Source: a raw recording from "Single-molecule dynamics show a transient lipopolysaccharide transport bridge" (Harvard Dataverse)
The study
The authors label one subunit of the machine (LptA, B, C, D or E), which carries LPS from the inner to the outer membrane, and film single molecules in bacteria (inferred to be live Escherichia coli), at 0.1 s per frame for tracking or more slowly for spot lifetimes. Some sets alter LptC or inhibit LpxC, each with controls.

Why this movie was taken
It is one of several tracking recordings of labelled LptA in cells induced with arabinose (concentration unknown) to make LptC(G153R), a mutant with disrupted LptA binding; uninduced cells are the control. Yellow to white: LptA (the file name suggests a JF dye; tag unknown). Blue: cell bodies from one inverted phase-contrast still taken about 32 s earlier, repeated in every frame and possibly offset. TIRF lights only the side of each cell next to the glass. 150 frames, 0.10 s apart, 0 to 15.2 s of a 51 s recording; 30.7 µm spot-rich crop, 0.080 µm per pixel. Smoothed, static background subtracted, fixed contrast, no bleach or drift correction. No stimulus during filming. Spots may also bleach, blink, leave the lit zone or be dye on the glass.

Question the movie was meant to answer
How do LptA molecules move or stay in place when LptC(G153R) is induced, compared with uninduced cells?

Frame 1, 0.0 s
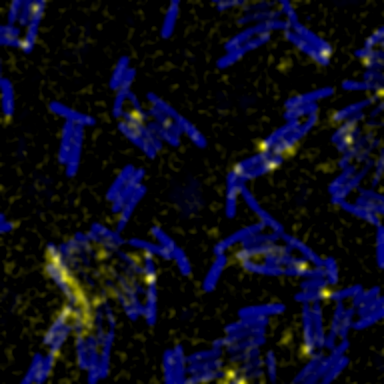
The system is the bridge that carries lipopolysaccharide (LPS) across the envelope of what are probably live E. coli. In other work, the ATPase LptB, with LptF and LptG, extracts LPS from the inner membrane and passes it through LptC to LptA in the periplasm, then to LptD/E, which inserts it into the outer membrane. LptA links both ends through matching folds, so a bridged molecule should be nearly immobile, whereas unbound LptA should diffuse through the periplasm. Induced LptC(G153R) probably competes with any normal LptC for the inner-membrane complex while docking LptA poorly, so more LptA might be freed or bridges might be shorter-lived. Motion and dwell times, compared with uninduced cells, would test this.

At this moment the rod-shaped cells lie in small clusters, and only some show compact LptA spots, usually one or a few per cell, at poles or along the sides; these are candidate single molecules. Many cells show none, consistent with sparse labelling or molecules outside the lit zone. One cell in a crowded cluster glows along its whole length, perhaps because it holds much more labelled LptA or has taken up dye nonspecifically. One frame cannot separate bridged LptA from a briefly caught mobile molecule or dye on the glass; persistence in place comes next.

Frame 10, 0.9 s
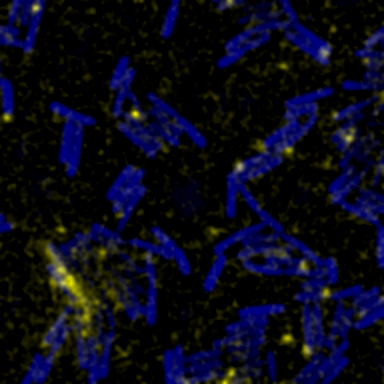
Over this first second, several LptA molecules hold their positions, as expected if they are anchored in bridges or otherwise bound. The spots on the central-left cluster, at the pole of an upper-right cell and on several lower-right cells stay within roughly 0.1-0.2 µm, while their brightness flickers. Free periplasmic proteins in other work usually cover several tenths of a micrometre or more per 0.1 s frame, so they would blur or wander.

Other molecules are lost. A bright spot on a thin cell beside the crowded cluster stays put until about 0.4 s and is gone by 0.6 s, without a visible track leading away. LptA may have unbound and diffused too fast to image, but bleaching or blinking fits equally well.

Along the glowing cell, the signal shifts in patches from frame to frame, perhaps from mobile LptA among many labelled molecules. Stationary spots also persist away from any cell outline, so immobility alone does not prove a bridge: some could be dye on the glass.

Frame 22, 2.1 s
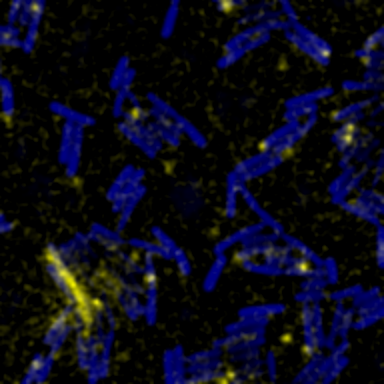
LptA shows three behaviours side by side: molecules held at fixed sites, one that creeps along its cell, and, in the glowing cell, a pool that probably moves faster. Spots on the central-left cluster and near the end of a lower-right cell stay in place throughout, so some LptA remains bound for at least 2 s, even in cells induced to make LptC(G153R). Without the uninduced cells, this cannot show whether such bridges are rarer or shorter-lived.

On the thin cell beside the crowded cluster, LptA appears at 1.4 s and, while flickering, travels about 0.6 µm toward the cell's upper end by 2.1 s. That is too far for a bridge fixed across the cell wall, yet far slower than free periplasmic diffusion, so this LptA is probably tied to a partner in one membrane only.

Other spots come and go. One at the junction of the lower-right cells is bright at 1.1-1.3 s and all but gone by 1.5 s, with no track leading away. A spot beside the glowing cell dims and recovers in place, which favours blinking over unbinding and rebinding.

The glowing cell's signal is concentrated mid-cell at 1.7 s and more even by 2.1 s, consistent with diffusing LptA, though fluctuating emission could contribute.

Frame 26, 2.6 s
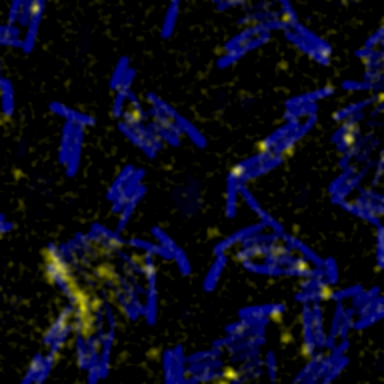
LptA becomes visible again at the bend of the central-right chain of cells, and it moves. A spot occupied this bend during the first second; one now emerges faintly at 2.2 s, is brightest at 2.6 s and shifts by about 0.5-0.6 µm over those 0.4 s. This could be the same molecule after a dark spell or another one, slowed by a membrane partner but not locked into a bridge. Its gradual gain in brightness fits blinking or movement deeper into the TIRF field better than a single capture step.

On the thin cell, LptA continues toward the upper end, by another 0.5 µm from 2.1 to 2.5 s, so slow transport along the envelope is not limited to one cell. A spot at the end of a lower-middle cell and others near the lower-right cells are seen only at 2.6 s, too briefly to call binding.

Bound LptA still persists: spots on the central-left cluster, along the central-right chain and at the lower-right cell end keep their places. The bright spot at the upper edge is lost between 2.1 and 2.2 s, leaving no track.

In the glowing cell, signal gathers toward the lower half at 2.3 s, then looks dimmer and more spread by 2.6 s, again compatible with mobile LptA but not tracking individual molecules.

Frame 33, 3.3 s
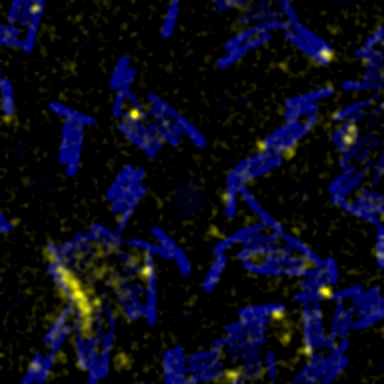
LptA's lasting immobile state and a slowly moving state now separate more clearly. At the central-right bend, the moving molecule seen from 2.2 s dims at 2.7 s and is lost by 2.8 s, with no further track. Release into fast diffusion, bleaching or blinking would look alike, so its 0.4-0.5 s stay is not a bridge lifetime. A neighbouring lower-right spot, held in place since the start, is lost in a single step between 2.7 and 2.8 s; such a step suits one dye bleaching or one molecule leaving.

By contrast, LptA at the lower-right cell junction, faint at 2.7-2.8 s, is bright from 2.9 s to 3.3 s without wandering, so that site holds a bound molecule or adsorbed dye. The spot at the end of the lower-middle cell has strengthened since 2.6 s and stays through 3.3 s.

On the thin cell, LptA reaches its uppermost position near 2.9 s, dims there, brightens again by 3.1 s and begins to drift back. Wandering both ways fits diffusion rather than directed transport. The central-left molecule remains anchored for over 3 s.

In the glowing cell, signal reaches the upper pole at 2.9 s but is mostly mid-cell by 3.3 s, compatible with a mobile LptA pool.

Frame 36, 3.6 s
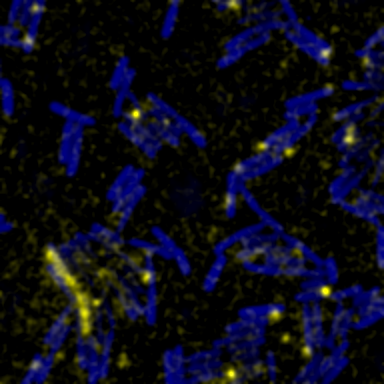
LptA becomes visible again in places that had gone dark, and where it does so it tends to move. A spot returns at the bend of the central-right chain by 3.4 s, about 0.6-0.7 s after the previous one was lost there, and shifts by about 0.4 µm before fading at 3.6 s. A new LptA is possible, but one dye recovering from a dark state is simpler.

In an upper-left cell, LptA emerges at 3.4-3.5 s near mid-cell and moves about 0.5 µm toward the pole by 3.6 s. A spot had occupied that pole during the first half second, so the molecule may be returning to it. On the thin cell, LptA drifts back by about 0.5 µm between 3.3 and 3.6 s. Motion this slow, and along the cell, suits LptA carried by a membrane partner such as the LptC- or LptD-containing complex rather than free in the periplasm.

Molecules on the central-left cluster and at the lower-right junction stay anchored, so LptC(G153R) induction has not removed every immobile molecule, if these are LptA.

In the glowing cell, signal moves from mid-cell at 3.3 s toward both ends by 3.6 s. Micrometre-scale redistribution this fast fits many LptA molecules diffusing in the periplasm, though blinking or two cells end to end could contribute.

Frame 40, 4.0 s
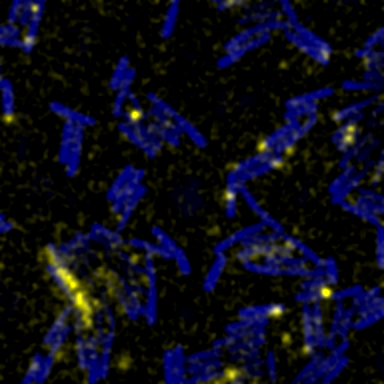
LptA keeps moving along some cells while staying held in others. On the thin cell beside the crowded cluster, the molecule has drifted back about 0.8-0.9 µm from its uppermost position by 3.8 s. It then drops to a faint remnant at the same place at 3.9 and 4.0 s. A remnant that stays put favours a dimming or blinking dye over release into fast diffusion.

In the upper-left cell, LptA lingers about midway between mid-cell and pole. Near the end of a lower-middle cell, a spot creeps by about 0.3 µm, perhaps slow, confined motion or a second molecule nearby. At the lower pole of a left-edge cell, LptA that has flickered in place since the start brightens through 4.0 s, so this is a change in emission or depth rather than a capture. The central-left and lower-right junction spots stay fixed, the former now for about 4 s.

In the glowing cell, signal leaves the ends and forms two mid-cell concentrations by 4.0 s, again compatible with mobile LptA, but fluctuating emission from many molecules could do the same.

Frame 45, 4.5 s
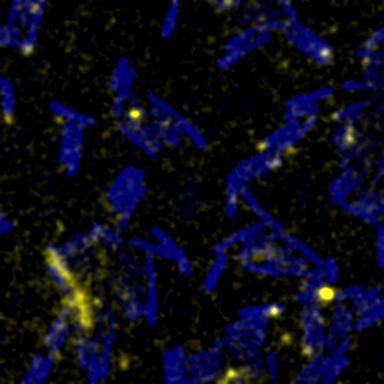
LptA runs along the upper-left cell to its pole. After hovering between mid-cell and pole, the spot moves about 0.8 µm between 4.2 and 4.5 s and is last seen at the pole. Including its start near mid-cell at 3.4 s, it has covered about 1.3 µm in 1.1 s. A molecule anchored at both membranes through the cell wall could not do this, so this LptA is probably attached at one end at most.

On the thin cell beside the crowded cluster, a spot is bright again at 4.2 and 4.3 s where one dimmed after 3.8 s, and is gone by 4.4 s; recovery in place favours blinking. At the lower-right junction, the fixed spot brightens by 4.1 s and stays brighter through 4.5 s. A second LptA joining the site would fit, as would a change in dye emission or in depth within the TIRF field. Just below the central-right bend, LptA weakens and is no longer distinct by about 4.5 s, without a track leading away. The central-left molecule stays anchored, now for 4.5 s.

The glowing cell's brightest region shifts from its lower half at 4.2 s to mid-cell at 4.4 s and back toward the lower end at 4.5 s, still compatible with a mobile pool.

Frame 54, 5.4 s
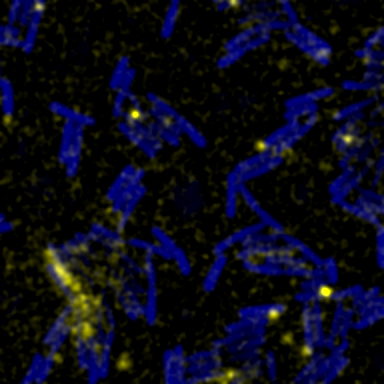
LptA at the lower-right junction switches in brightness while staying in place. The brighter state drops at 4.8-4.9 s, recovers most of its strength by 5.0 s and holds it to 5.4 s, with a centre shift of roughly 0.1-0.2 µm. This supports two emitters at the site, one of them flickering, and a dip that recovers so quickly favours blinking over release.

In the upper-left cell, the molecule that had run to the pole by 4.5 s is no longer visible from about 4.6 s; bleaching, blinking or rounding the pole out of the lit zone would all fit. At the end of the lower-middle cell, LptA wanders about 0.4 µm away from the tip by 4.9 s and back by 5.4 s, so it is bound to something that moves slowly. The central-left molecule remains anchored.

The glowing cell's lower part, a separate bent stretch visible since the start, looks patchy and broad at 5.4 s. Spread of this size is within its usual frame-to-frame variation, so it fits a small number of mobile LptA molecules caught in one exposure. The bend and the total length of about 8 µm suggest that two cells may lie end to end.

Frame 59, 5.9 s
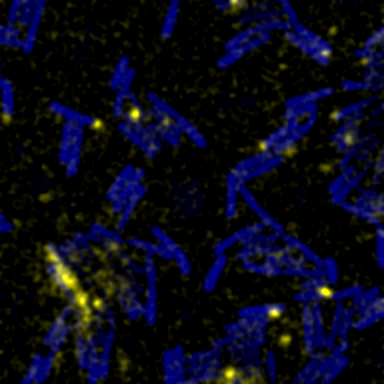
LptA at the far end of an upper-left cell, held within about 0.1 µm since the start, is lost at 5.5 s. It falls to about half brightness at 5.2-5.3 s, recovers, then disappears within one frame, with no track leading away. A visible stay of 5.5 s shows lasting immobility, but its end could be release or, just as well, bleaching of one dye.

At the tip of the T-shaped cluster's crossing cell, LptA appears between 5.6 and 5.7 s and holds for three frames. This abrupt arrival suits capture of diffusing LptA, but also dye switching on or sticking to the glass. Beside the glowing cell, the spot that has flickered in place since the start dims at 5.5-5.6 s and becomes brighter from 5.7 s, so its gain is a change in emission or a second molecule, not a first arrival.

On a lower-right cell, LptA falls to a faint remnant by 5.6-5.7 s without a track. The spot at the lower-middle cell end nearly disappears at 5.6 s and recovers in place, favouring blinking. The central-left molecule stays anchored, now nearly 6 s.

The glowing cell's lower stretch is narrow again from 5.5 s and its signal brightens mid-cell by 5.9 s, compatible with mobile LptA.

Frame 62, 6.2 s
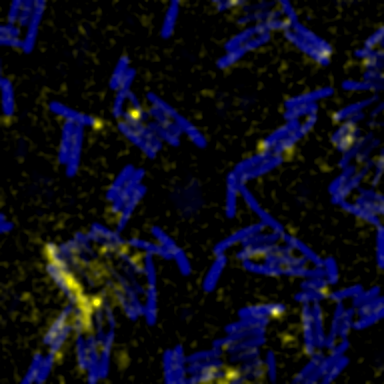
LptA at the lower-right junction nearly disappears in a single step. Its spot stays bright to 6.1 s, falls to less than half at 6.2 s and fades further, with no track leading away. Together with the earlier flickering between two brightness levels, this fits two emitters at the site going dark one after the other, but one dye with changing emission is not excluded. Abrupt loss could be release from a bridge, bleaching or blinking; recovery in place would favour blinking.

The spot at the T-cluster tip has now held its place for about 0.5 s, which suits bound LptA better than free diffusion, though adsorbed dye would look the same. The one beside the glowing cell, present since the start, has held for over 6 s, as has the central-left molecule. Farther along the central-right chain, LptA that is dim at 6.0 s strengthens in place by 6.2 s, again favouring blinking.

In the glowing cell, the lower half refills into a more continuous band by 6.2 s, compatible with mobile LptA.

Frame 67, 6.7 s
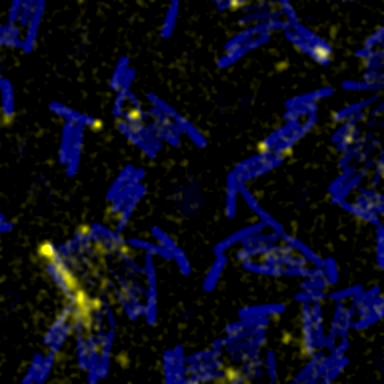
LptA in the glowing cell becomes concentrated at its upper pole, in a compact spot that is only hinted at by 6.6 s and very bright at 6.7 s, while the band along the cell remains. A molecule or small group caught at the pole would fit better than the whole pool moving there, but a dye switching on or landing on the glass is equally possible; one frame is too little to call binding.

On the upper edge of the crowded cluster, LptA appears at 6.5 s and holds through 6.7 s. At the pole of the upper-right cell, the signal spreads, shifts by about 0.3 µm and brightens, suggesting confined motion or a second molecule.

At the tip of a lower-middle cell, LptA weakens unevenly from 6.4 s and is gone at 6.7 s, without a track. The lower-right junction has not regained its bright spot, though 0.5 s cannot exclude a longer dark state. The T-cluster tip and central-left molecules stay anchored.

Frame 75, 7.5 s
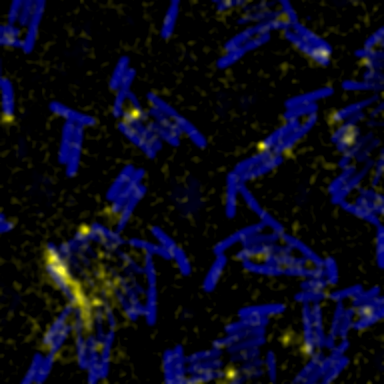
LptA at the T-cluster tip is lost after holding its place for about 1.7 s: it is still bright at 7.3 s, almost gone at 7.4 s and absent at 7.5 s, with no track leading away. This stay is long enough to mean real immobilisation, but its end could be release, bleaching, blinking, or dye leaving the glass, so it is not yet a bridge lifetime. The spot on the crowded cluster's upper edge has held for about 1 s; the one beside the glowing cell and the central-left molecule have stayed since the start. On a lower-right cell, LptA that faded at 5.6 s is bright again in the same place from 6.8-6.9 s, which favours a dark state of over 1 s rather than a broken bridge.

In the glowing cell, the polar concentration lasts only to 6.8 s, so stable capture there looks unlikely. Signal gathers toward the lower half at 7.0-7.1 s, evens out, then favours the upper half at 7.5 s, compatible with a mobile LptA pool or fluctuating emission.

In the right-edge cluster, a broad patch changes shape between frames while its brightest part stays in place, suggesting several emitters, one of them fixed.

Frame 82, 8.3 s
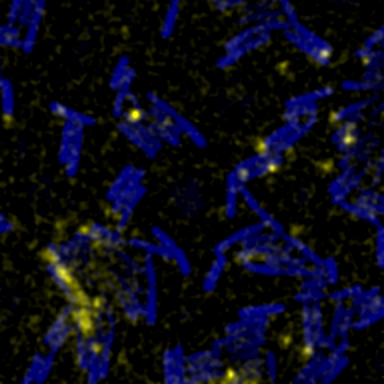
LptA becomes visible again on the central-right chain, while another molecule creeps at the upper edge. The chain spot is absent at 7.8 s, bright at 8.0 s, dimmer at 8.1-8.2 s and brighter again at 8.3 s, with shifts of no more than about 0.3 µm. LptA had been seen near there at 0.0 s and around 4.0-4.5 s, so repeated docking at a favoured site, or one dye switching on and off, would fit better than a first capture.

In the upper-edge cluster, a faint spot at 7.5 s brightens and shifts by about 0.6 µm by 8.2 s: slow motion along the cell, as expected for LptA on a single membrane partner. At one end of the T-cluster's crossing cell, opposite the tip vacated at 7.3-7.4 s, LptA appears at 8.1-8.3 s, too recently to call binding.

The spot beside the glowing cell nearly merges into the haze at 8.2 s and is distinct again at 8.3 s, still in the place it has held since the start. The central-left molecule stays anchored beyond 8 s.

In the glowing cell, signal favours the upper half until 7.8 s, then the middle, and reaches a patch near the lower end by 8.3 s, compatible with a mobile LptA pool.

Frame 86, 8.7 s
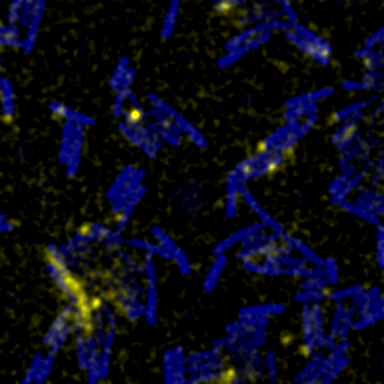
LptA in the right-edge cluster, anchored since the start, is lost after 8.5 s. Its bright spot is distinct at 8.5 s and absent from 8.6 s, leaving the dimmer neighbouring signal, with no track leading away. More than 8 s in one place fits a stable bridge or adsorbed dye; the end fits release, bleaching or blinking.

In the upper-edge cluster, LptA that has been creeping along its cell drops out at 8.3 s and returns brightly from 8.4 s, so it blinks while it moves. On the upper-right cell, a second spot appears at 8.6 s beside the fixed polar one.

Near the central-right chain's bend, one spot fades at 8.4 s and is lost at 8.5 s; a spot reappears at 8.6 s about 0.3-0.5 µm farther along, as a slowly moving molecule that blinked, or a second one, would do. Its neighbour dims and recovers in place, favouring blinking. At the end of the T-cluster's crossing cell opposite the earlier tip, LptA has now held for about 0.5 s. The spot beside the glowing cell and the central-left molecule stay anchored.

The glowing cell's lower end dims at 8.6 s and refills at 8.7 s, compatible with a mobile LptA pool or fluctuating emission.

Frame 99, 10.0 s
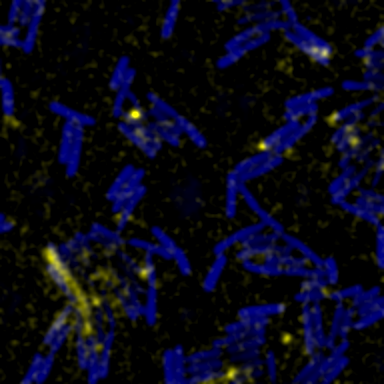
LptA is lost from several sites where it had been held. The spot on the crowded cluster's upper edge, seen there since 6.5 s, is bright at 8.9 s, gone by 9.1 s and still absent at 10.0 s, a stay of about 2.4 s. Two neighbours near the central-right bend vanish between 9.1 and 9.4 s and stay dark, while the next molecule along the chain remains. LptA at the end of the T-cluster's crossing cell, opposite the tip occupied earlier, fades from 9.0 s after about 0.8 s. Release, bleaching or dark states are all possible.

On the thin cell beside the crowded cluster, LptA is visible by 8.9 s and lasts to 10.0 s, more than 4 s after its last noted loss and about 0.6 µm from where that one was last seen. Because LptA creeps along this cell, the same molecule after a long dark state or a newly captured one would both fit. On the upper-right cell, a second LptA moves beside the fixed polar one.

In the right-edge cluster, a second spot lights again at 9.7-9.8 s where one was lost after 8.5 s, favouring a dark state of about 1 s over a broken bridge. The spot beside the glowing cell dims at 9.4 s and recovers in place. The glowing cell's signal moves from its lower half to its upper pole, again compatible with mobile LptA.

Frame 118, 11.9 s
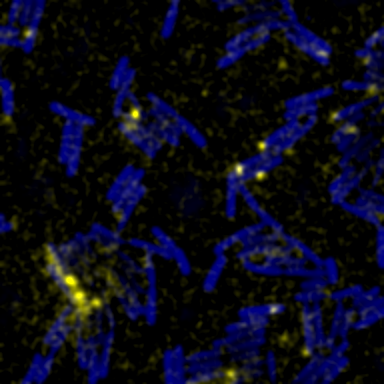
LptA becomes visible again on the central-right chain, but not where it was lost. After about 2 s of darkness, one spot returns near the bend by 11.3 s and another by 11.4-11.6 s, lying roughly 0.3-0.6 µm and 1 µm from the two seen before 9.4 s, and both shift by several tenths of a micrometre. Slowly moving molecules that went dark and travelled meanwhile would fit, and so would newly captured ones; blinking at a fixed site does not. The losses at 9.1-9.4 s still cannot be counted as bridge breakage.

On the thin cell, LptA creeps by roughly 0.6 µm along the cell from its position near 9 s to 11.1 s, then dims and is almost gone by 11.3 s. At the tip of the lower-middle cell, dim LptA reappears by 10.0 s and holds there until it begins to move inward at 11.9 s. LptA also appears on an upper-left cell by 11.3 s and holds for 0.6 s.

The glowing cell's signal leaves its upper pole and forms two bright mid-cell foci at 11.9 s, too new to call binding. The spot beside it and the central-left one have now held for nearly 12 s, suggesting very stable attachment or adsorbed dye.

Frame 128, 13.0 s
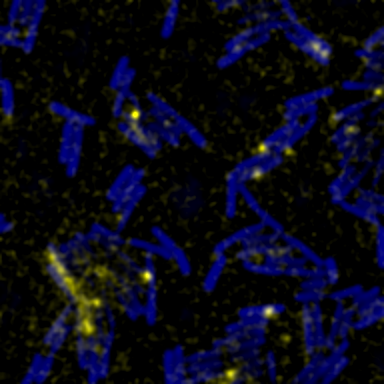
LptA at the end of the lower-middle cell moves inward: between 11.8 and 12.5 s the spot leaves the tip, brightens and settles about 0.9 µm away, where it stays to 13.0 s. A molecule bridged through the cell wall should not travel this far, so LptA here is probably attached in one membrane, with the gain in brightness marking movement deeper into the lit zone or a second emitter.

On the central-right chain, the molecule at the bend wanders and weakens from 12.1 s and is gone by 12.6 s. Its neighbour dims and returns by 12.8 s, about 0.2-0.3 µm away, so blinking with slow confined movement or a second molecule could explain it.

On the upper-right cell, a second LptA appears about 1 µm from the fixed polar spot near 12.4 s and drifts toward it, looking double at 13.0 s. LptA fades from the upper-left cell, while one reappears on the thin cell at 13.0 s. The central-left spot and the one beside the glowing cell remain anchored.

In the glowing cell, the two mid-cell foci of 11.9 s merge into a continuous band by 12.1 s, so stable capture there is unlikely. Signal then strengthens along the bent lower stretch that has been visible since the start, brightest at its tip at 13.0 s, compatible with mobile LptA.

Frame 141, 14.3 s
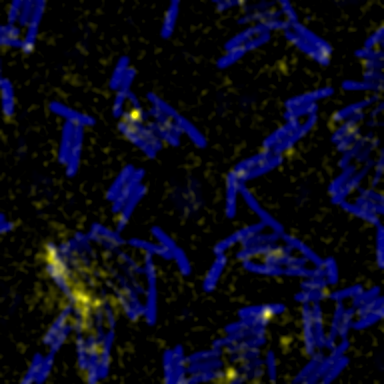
LptA, or its dye, is lost from several sites, including one of the longest-held. On the central-right chain, a molecule anchored since the start dims from 13.1 s and is gone by about 13.5 s, after some 13 s in place; a slowly moving neighbour is lost by about 13.8 s, while a fainter one stays. On the thin cell, the spot is bright at 13.0 s, a faint remnant at 13.2 s and gone by 13.4 s. A right-edge spot that had been wandering fades over about 0.7 s. None leaves a fast track, so release, bleaching and dark states remain unresolved.

In the upper-left cell, LptA again moves toward the pole: seen intermittently from 13.3 s, it lies near the pole by 14.1-14.3 s, about 0.8-1 µm from its place at 12.9 s. The same molecule flickering as it creeps is the simplest reading, repeating the run seen there at 3.4-4.5 s.

On the upper-right cell, the double signal becomes single by 13.7 s, so the moving second emitter has gone and the fixed one remains.

The glowing cell's lower tip dims by 13.2 s, and signal favours both ends of the main band by 14.3 s, compatible with a mobile pool. The spot beside it and the central-left one have held for over 14 s.

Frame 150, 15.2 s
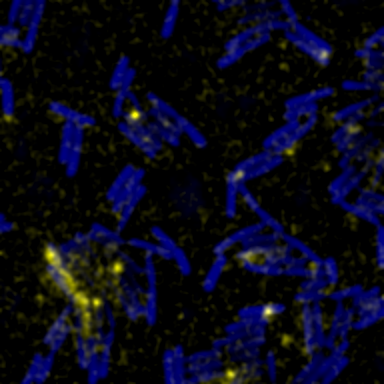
LptA, or its dye, still switches between visible and dark as this sequence ends. At the end of a lower-middle cell, the spot dims from 14.5 s, is lost by 14.7 s and returns within about 0.3 µm, bright again by 15.1 s, favouring blinking over unbinding. In the right-edge cluster, a fixed site dark since about 10 s relights in place at 14.8-15.0 s. LptA also reappears at the bend of the central-right chain and holds from about 14.7 s. On the thin cell, another visit peaks at 14.6 s, about 1 µm from the previous one, and ends by 14.9 s. The upper-left spot is also lost by about 14.9 s.

Inside the crowded cluster, LptA appears at 15.1 s and brightens by 15.2 s, shifted about 0.3 µm, too briefly to call capture. A bright spot flashes outside any cell outline at 14.9-15.0 s, suggesting that dye landing on glass can mimic such arrivals.

The glowing cell's signal goes from mid-cell at 14.7 s to its upper pole at 15.2 s, compatible with a mobile pool. The neighbouring spot and the central-left one have both held for the whole 15 s. Immobile and slowly moving signal therefore both persist after LptC(G153R) induction; whether bridges are rarer or shorter-lived needs the uninduced control.

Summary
In other work, LptB2FG extracts LPS from the inner membrane and passes it through LptC and LptA to LptD/E in the outer membrane. Bridged LptA should be nearly still, while free periplasmic LptA diffuses too fast to form a sharp spot. Here candidate LptA shows three behaviours. Some stayed at fixed sites: the central-left spot and the one beside the glowing cell from 0 to 15.2 s, a chain spot for about 13 s, and the T-cluster tip spot for about 1.7 s (5.7-7.3 s). Others crept along their cells by 0.5-1.3 µm within seconds: on the thin cell (1.4-4.3 s), the upper-left cell (3.4-4.5 s) and the lower-middle cell (11.8-12.5 s). One glowing cell redistributed its signal throughout, compatible with a fast pool. Spots vanished without fast tracks, and some fixed sites relit in place (right edge, lower-right cell), favouring blinking there. At the central-right bend, spots returned after about 2 s but 0.3-1 µm away, so fixed-site blinking does not explain them. No overall trend beyond this turnover is established.

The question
This movie answers the question only partly. With LptC(G153R) induced, some LptA, or dye resembling it, stays within about 0.1 µm for seconds, and about a quarter of the longer-lived tracks instead move slowly, at roughly 0.03-0.1 µm²/s. That resembles membrane-bound complexes (about 0.05 µm²/s for cytochrome bd domains in the E. coli inner membrane, PMC4276291) more than free periplasmic protein. Among spots followed for at least eight frames, slow movers made up 24, 25, 28 and 58% in four induced recordings and 18 and 11% in two uninduced ones (one inferred from its file name); spots lasting nearly 15 s were rare in both (3-6%). This hints that the mutant loosens LptA, but the recordings are few, vary widely and are not matched for brightness. Disappearances cannot be read as bridge breakage because of bleaching, blinking and exit from the TIRF zone, so bridge lifetime remains unanswered.

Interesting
1. One cell, or two end to end, glows along about 8 µm and barely dims in 15 s; at least three others glow at about a fifth to two fifths of its brightness. In the glowing cell, end-to-end imbalances last a few tenths of a second and finer patches about one frame, as diffusion predicts. It may hold far more labelled LptA, or be damaged and take up free dye; I am unsure which. A viability stain, a tag-free strain given the dye, and photobleaching half of the cell would help.

2. Slow LptA could be held by LptB2FGC in the inner membrane or by LptD/E in the outer one, without the other end joined. Since G153R weakens the LptC-LptA link, LptA attached only to LptD/E is a reasonable guess, with low confidence. Two-colour tracking with LptB and LptD would decide.

3. Some places light repeatedly: the thin cell (gaps from under 1 s to over 4 s, at shifting positions), the right edge (same place after about 1 s and 5 s) and the central-right chain. Short gaps in place are likely blinking; long ones could be repeated docking. Dark times from fixed cells would test this.

